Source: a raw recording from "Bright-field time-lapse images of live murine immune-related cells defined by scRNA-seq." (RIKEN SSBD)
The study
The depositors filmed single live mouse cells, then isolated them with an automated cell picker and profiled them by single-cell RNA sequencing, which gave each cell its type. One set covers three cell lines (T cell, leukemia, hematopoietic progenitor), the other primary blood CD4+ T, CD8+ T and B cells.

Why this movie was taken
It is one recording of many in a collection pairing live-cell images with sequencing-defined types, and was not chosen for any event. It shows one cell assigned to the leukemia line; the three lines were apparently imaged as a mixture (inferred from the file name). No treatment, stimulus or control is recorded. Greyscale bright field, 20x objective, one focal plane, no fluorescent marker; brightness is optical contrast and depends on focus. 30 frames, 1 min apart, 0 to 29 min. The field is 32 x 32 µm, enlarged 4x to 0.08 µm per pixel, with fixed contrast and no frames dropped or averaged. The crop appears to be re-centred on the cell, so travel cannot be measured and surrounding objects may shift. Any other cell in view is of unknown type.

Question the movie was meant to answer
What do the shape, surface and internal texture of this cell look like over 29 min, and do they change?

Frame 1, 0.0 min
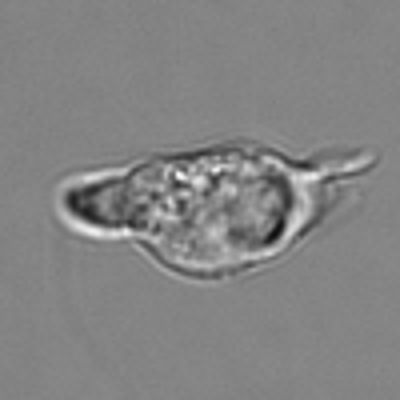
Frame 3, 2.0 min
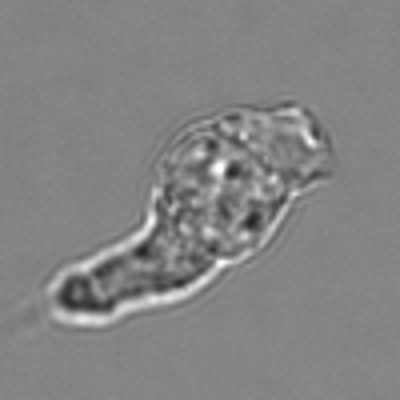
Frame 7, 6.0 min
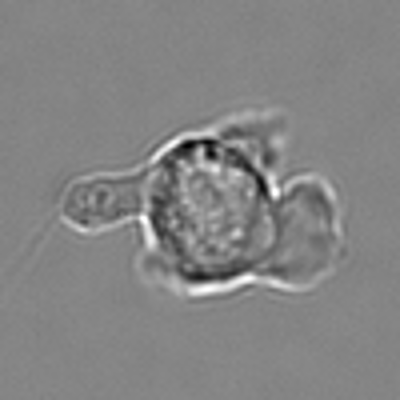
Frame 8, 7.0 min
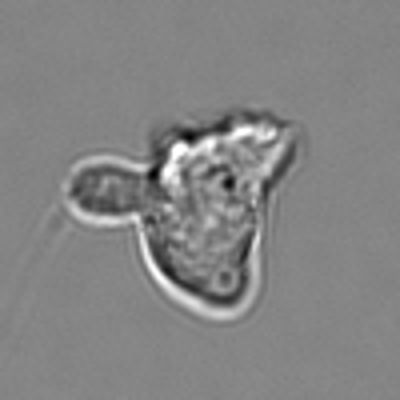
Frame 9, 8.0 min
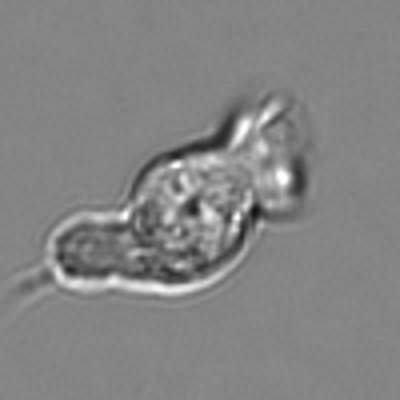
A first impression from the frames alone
A fast, polarized crawler in a line whose other viewed cells were rounder and slower. Seen with dish-corrected measurement in the notes: net travel was about 66 µm in 29 min, against about 1, 10 and 17 µm in three other recordings of this line. Inference: the line may contain a motile state, the cell may differ in cycle stage or activation, or contact with the other lines may have induced it; a wrong link between image and transcriptome is also possible. Because the cell was sequenced, behaviour can be tied to expression.

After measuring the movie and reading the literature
One of four leukemia cells crawled far
Of four mouse leukemia cells filmed for half an hour, one crawled about 66 micrometres with a clear front and rear while the other three ended 0.5 to 17 micrometres from where they began, and four cells are too few to say whether crawling is a passing phase or a separate kind of cell.

What cannot be tested comes first: why this cell moves. That needs all the leukemia recordings and their sequences; four leukemia movies and no expression data were examined.

One of the four leukemia cells crawled. It has a narrow rear bulb with a fibre behind it and a front that throws out sheets and ruffles. The crop follows the cell, but fixed background texture can be registered from frame to frame, with two-minute shifts equal to the sum of one-minute shifts in all 26 usable cases. Net travel was 66 µm along a 107 µm path, against 17, 10 and 0.5 µm net in the other three, matching the first reader. Random re-orientation of the same steps gives 19 µm, and its movement points away from the rear bulb in 24 of 25 five-minute windows. The other three do no better than random.

Cropping could have produced false travel, so it was checked. The 66 µm total depends on one weakly matched step, and the cell touches the crop edge in frames 20-25. Before either problem it had already gone 39.5 µm in 18 min, against at most 10.7 in the other leukemia cells. The nearly still cell, the uncorrelated steps of a same-plate T cell and the alignment with polarity argue against drift.

The other three were not simply round. One gains a rear bulb and ruffling front from about frame 14; another is elongated at its start and end, and faster at its end. I infer that cells of this line pass between rounded and polarised forms and that this is ordinary amoeboid crawling caught in a long run. I hold that at about 60%, because several results go against it: no cell was seen to start or stop a run; the crawler's slowest ten minutes (16.6 µm) almost equal the best of any other leukemia cell (17.2 µm); and elongation did not predict the next step. A stable motile subset remains open. The same-plate T cell moved 21.5 µm, more than any comparison leukemia cell, so plate conditions or a mislinked transcriptome are also not excluded.

The nearest paper opened is PMC7010256: CLL cells polarise spontaneously, and polarised ones travel more. PMC9763939 shows uropod crawling in human CLL lines, and that path length overstates migration in protruding cells, as seen here. What is left is one more example, in a mouse line, in a collection where each cell was sequenced. The likely source paper could not be read.

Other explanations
1) A stable motile subset (subclone, cell-cycle or activation state), about 20%. For: the near-absence of overlap in 10-min travel and the nearly four-fold gap in net travel. Against: polarised shape arises within a recording in another leukemia cell; n = 4 cannot show two classes. Untested.
2) Wrong link between image and transcriptome, or a migratory contaminant, about 8%. For: it is the outlier, and the one T cell opened, on the same plate, out-travelled every comparison leukemia cell (21.5 µm). Against: that T cell did so mainly in a two-minute hop, with no uropod; the crawler's area (231 µm²) is near the other leukemia cells (228-239; T 204, progenitor 216, one cell each, weak); its body plan recurs in plate3_16. Picking record not available.
3) Induction by the other lines, or plate or substrate conditions, about 10%. For: both cells opened from plate 9 travelled beyond random expectation; no other leukemia cell opened comes from plate 9. Against: no contacting cell visible in the crop. Untested.
4) Artefact (drift, flow, re-centring, registration), about 2%. Against: exact closure, the 0.5 µm control, uncorrelated same-plate steps (r 0.19, -0.04), travel aligned with cell polarity, 39.5 µm before any edge contact or weak link.

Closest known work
Nearest: PMC7010256 (opened, passages read): cultured CLL cells polarise spontaneously (10-38%), with leading edge and uropod, and polarised cells move more than round ones. Same: round and polarised cells coexist and the polarised travel. Differs: primary human CLL, not a mouse line. Left as new: only that one mouse leukemia-line cell of four does this in a collection with a transcriptome per cell.
PMC9763939 (opened, passages read): CLL lines MEC-1 and HG-3 crawl spontaneously with uropods; protruding non-migrators have long paths, so maximum distance is the better measure. Same path/net contrast. Differs: human lines, confined under agarose, comparison mainly between lines.
PMC7349263 (opened, passages read): untreated human B-ALL cells move along random paths. Differs: patient-derived, drug response.
PMC10416804 (opened, passages read): melanoma cells in different migratory states isolated and sequenced singly. Differs: solid tumour spheroid.
PMC4328143 (abstract only): stochastic switch to fast amoeboid motility in zebrafish; a different, stable-bleb mode.
PMC11081631 (opened, passages read): same kind of picking robot, other cells and question.

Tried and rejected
Re-centring, registration or drift as the cause: rejected. The record's statement that travel cannot be read from the crops: true of crop position, but background texture recovers it. A strict split into a crawler and round cells: not supported, 2 of 3 comparison cells polarise or elongate at times. Elongation as a predictor of the next step within a cell: no relation in any of the six cells. Five-minute mean elongation against speed: rho 0.62 and 0.51 in plate14_22 and plate3_16, 0.14 in the main cell, -0.16 in plate2_36 (overlapping windows, no p value). Not testable here: bimodality, expression, cell cycle, doublet score, picking record.

